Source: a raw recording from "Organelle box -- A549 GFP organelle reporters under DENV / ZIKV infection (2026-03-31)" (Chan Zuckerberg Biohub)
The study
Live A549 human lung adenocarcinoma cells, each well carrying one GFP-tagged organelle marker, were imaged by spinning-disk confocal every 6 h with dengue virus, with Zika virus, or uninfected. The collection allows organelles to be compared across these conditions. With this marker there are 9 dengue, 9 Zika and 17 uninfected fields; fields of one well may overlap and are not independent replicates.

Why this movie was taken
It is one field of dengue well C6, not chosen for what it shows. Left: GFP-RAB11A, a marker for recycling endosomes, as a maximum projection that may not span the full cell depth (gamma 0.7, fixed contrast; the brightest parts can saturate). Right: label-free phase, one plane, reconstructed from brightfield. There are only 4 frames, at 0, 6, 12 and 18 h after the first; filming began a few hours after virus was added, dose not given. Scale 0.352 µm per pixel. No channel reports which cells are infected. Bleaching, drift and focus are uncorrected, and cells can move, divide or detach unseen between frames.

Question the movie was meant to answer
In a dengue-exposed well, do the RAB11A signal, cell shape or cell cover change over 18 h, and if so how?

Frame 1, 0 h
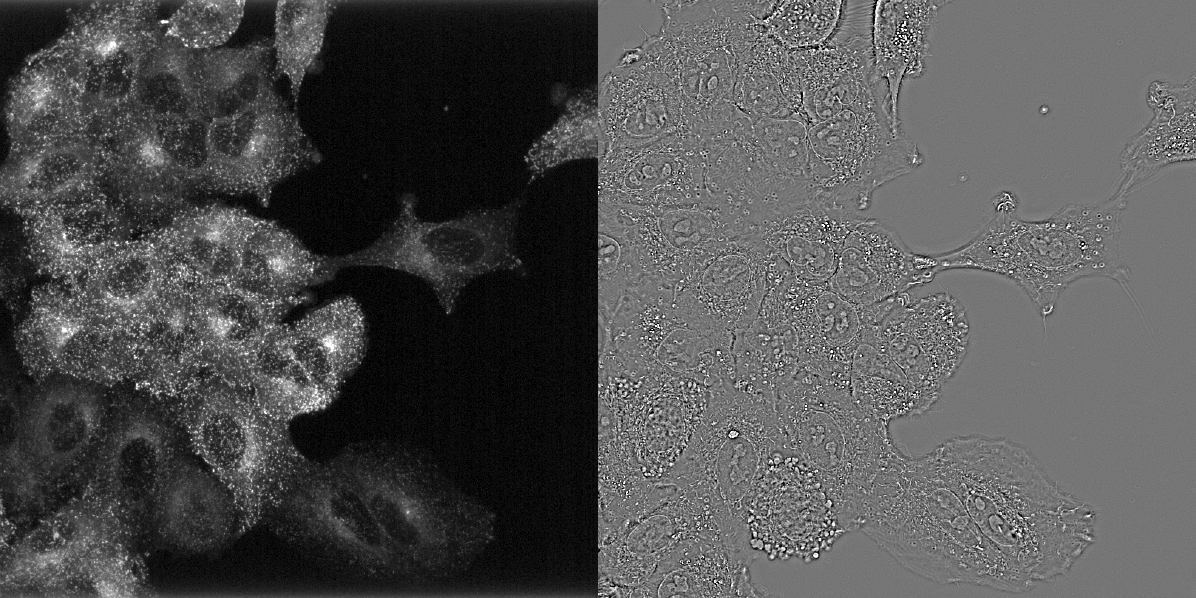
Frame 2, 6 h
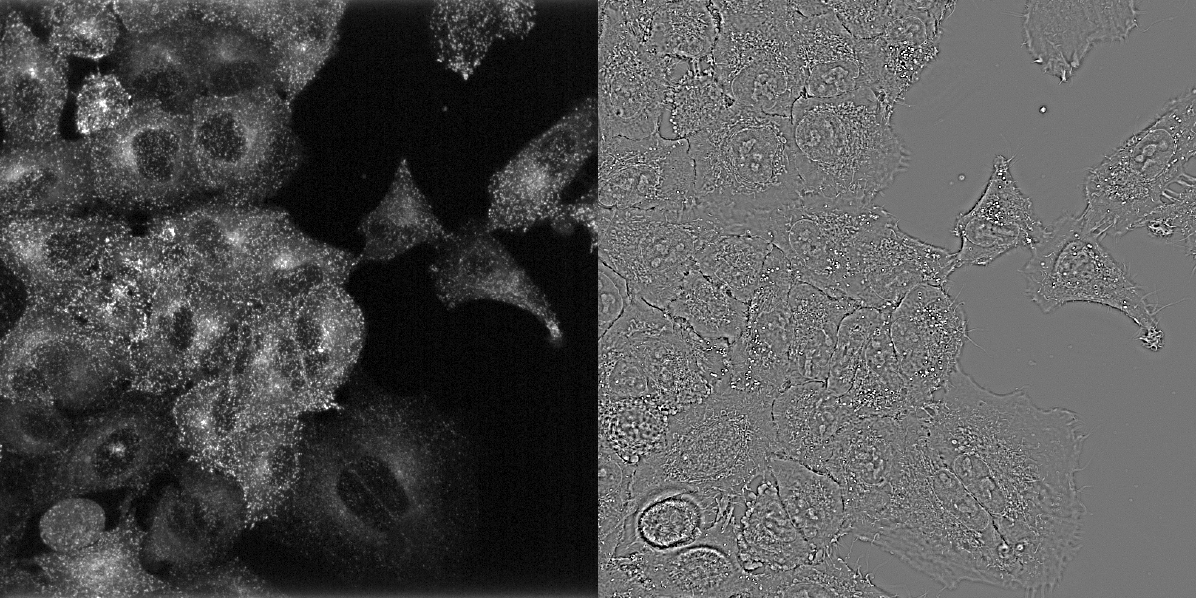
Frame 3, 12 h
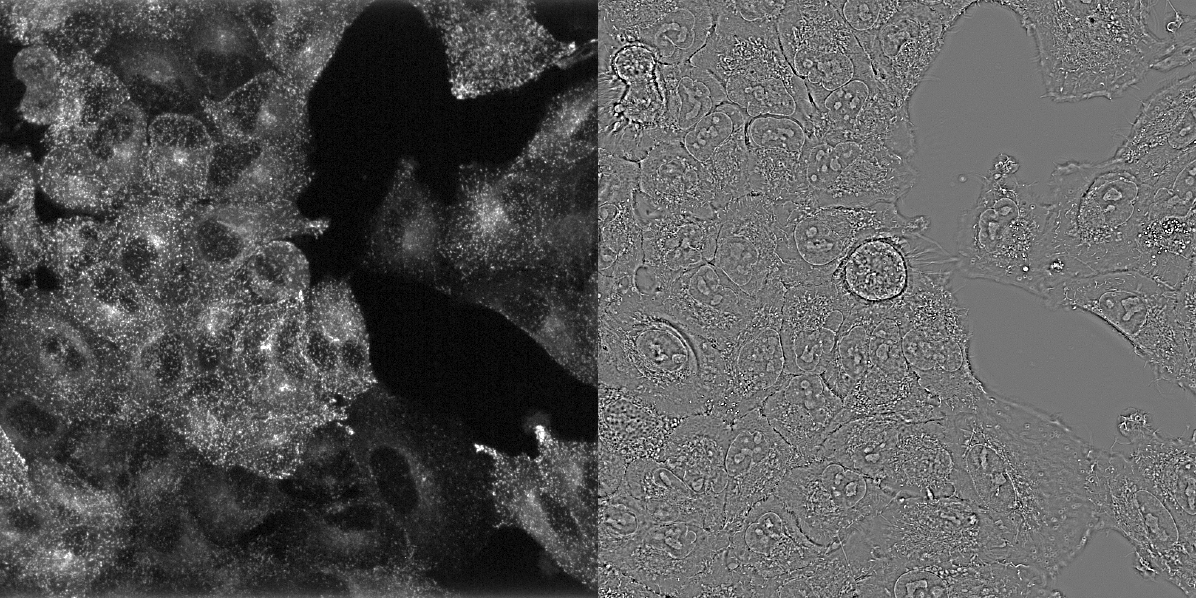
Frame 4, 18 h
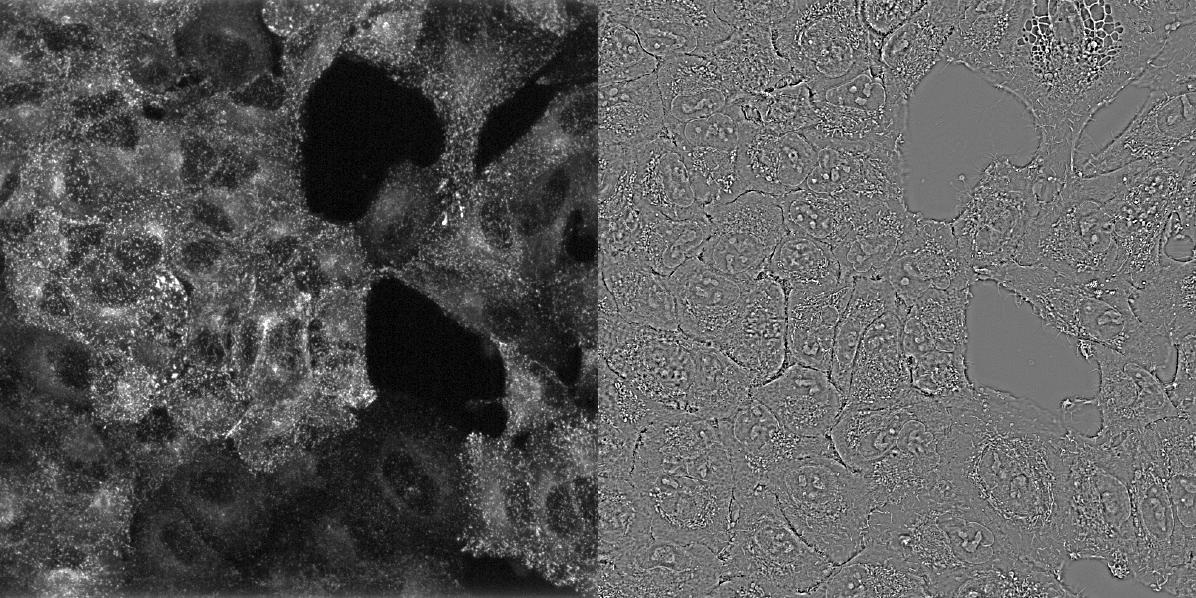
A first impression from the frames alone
Honeycomb of perinuclear vacuoles without clear RAB11A rims. Seen: at 18 h one cell holds a tightly packed honeycomb of phase-outlined vacuoles up to about 5 µm wide. RAB11A in the same cell stays finely punctate and does not clearly outline them. The earlier comparison found no such honeycomb in three uninfected or two other dengue fields. Known: Zika virus can vacuolate some cells, and swollen late endosomes, macropinosomes or dilated ER can look like this. Inference: the vacuoles probably belong to a compartment other than the RAB11A recycling one, which narrows the candidates. This is one cell at one time, its infection state is unknown, and its perinuclear region was mostly out of view at 12 h, so it may be ordinary stress.

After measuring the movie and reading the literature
Honeycomb vacuoles in two dengue-well cells
By 18 h, one lung cell in each of two of the four dengue-well fields I viewed was packed with clear bubbles not visibly coated by a recycling-endosome marker; none of three uninfected fields had such a cell, but whether these cells were infected is unknown.

What cannot be tested here comes first: no channel shows infection, and none marks ER, late endosomes or fluid uptake. Cause and compartment are inference.

The observation is confirmed and repeats once. At 18 h a spread cell in DENV_6 has its nucleus flanked by tightly packed vacuoles, median 2.0 and up to 5.1 µm across. A second cell, in DENV_3, is packed from end to end with vacuoles up to 3.8 µm. The fields do not overlap. So the count is one cell in each of two of four dengue fields, none in one Zika field, none in three uninfected fields. A detector ranks these two frames first and second of 32 (44.7 and 38.8 µm², next 22.5, uninfected at most 15.1), but I tuned it knowing them. The Zika field has two cells with giant crescent lumens by the nucleus, another form, seen by eye.

RAB11A does not visibly coat the vacuoles. It is lower in lumens than at their rims by 16% and 12% of the local mean (42 of 51 and 66 of 91 vacuoles), and within the honeycomb it keeps rising beyond the wall instead of peaking there. The channels are aligned to about a pixel. This fits RAB11A puncta lying between fluid-filled lumens. Against it, DENV_3 shows a slight maximum just outside the lumens when surroundings are included. Because GFP is a maximum projection of unknown depth and phase is one plane, signal above or below can hide a weak coat; a strong one is unlikely. The projection cannot have created the vacuoles, which are in phase, and neighbours look normal, so reconstruction or focus is an unlikely source. Six-hour sampling and the frame edge hide onset.

I favour rare virus-associated vacuolisation at 55%, against sporadic stress at 40%. Against me: field counts are not significant (p=0.29; 0.18 with Zika pooled), fields share one well, two dengue fields lack it, and one uninfected cell carries many small dark vesicles. Dilated ER and swollen endolysosomes are about equally possible, so the claim that RAB11A 'narrows the candidates' is true but weak.

Vacuolisation is known for dengue in blood monocytes (PMC8121593) and for Zika in myoblasts (PMC7508361). I found no report in dengue-exposed A549, but searches were few and the main Zika paper could not be opened. What is left as new is the honeycomb form in two A549 cells. The next step is a blind 18 h count in all 35 fields and in the SEC61B and EEA1 wells, then viral antigen staining.

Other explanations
1) Sporadic stress or dying-cell vacuolisation unrelated to virus, 40%. For: two cells, no infection label, small dark vesicles in an uninfected cell, and A549 (K-Ras G12S) vacuolates under a drug (PMC9267113). Against: no honeycomb in 12 uninfected frames. 2) Swollen endolysosomes or macropinosomes as the compartment, viral or not: undecided; BK polyomavirus vacuoles are Rab7/LAMP1-positive and ER-negative. 3) RAB11A-coated vacuoles, 10%: no wall peak, but a coat adding up to about 10-15% of local signal would be missed in a projection, and DENV_3 has a slight maximum. 4) Lipid droplets, under 5%: refractile granules elsewhere look bright, whereas these lumens are dark or neutral and polygonal; no lipid stain. 5) Reconstruction or focus artefact, under 2%: neighbours in the same frames look normal.

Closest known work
Nearest opened for dengue: PMC8121593 (passages read): vacuolated monocytes 82.5% with dengue against 24.1% mock at 24 h in whole blood, correlated with TNF-alpha. Same: dengue exposure, cytoplasmic vacuoles, about a day. Differs: blood phagocytes, stained smears, most cells affected, no organelle marker. Nearest opened for Zika: PMC7508361 (passages read): paraptosis-like vacuolisation of Zika-infected myoblasts at 48 h. PMC6971992 (passages read): review, ER-derived Zika vacuoles. PMC9555206 (passages read): Zika vacuoles in neural progenitors. Mechanistic alternatives: PMC11581322 (passages read), BK polyomavirus endolysosomal vacuoles; PMC9267113 (passages read), drug-induced methuosis in A549. Monel 2017 (PMC5470047) could not be opened, so what it says of dengue is unchecked. Left as new: the live honeycomb form in two A549 cells of a dengue well, with RAB11A low in the lumens and not visibly coating them.

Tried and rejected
A fixed-threshold lumen detector missed most of the visible honeycomb. A giant-lumen detector scored 0 in Zika and its only hit of 32 frames was one in DENV_3 f1, not examined further; having failed its positive control it counts for nothing, and giant lumens rest on eye alone. The segmentation of checks was contaminated by neighbouring cells: its 5.7 µm maximum, 7-10% contrast and odd bright lumen centres are replaced by a check. Rim contrast alone (z about 5) could pass for a coat; the profiles favour low signal inside lumens instead. Earlier 'two among several hundred cells' is withdrawn: cells were not counted. Hand-outlined Zika lumens (two outlines in one cell, 74 and 73 µm²) have GFP 144 and 107 inside, 195 and 163 at the rim, 236 and 293 outside. ZIKV_3 was refused (limit); uninfected1_7 was not tried.

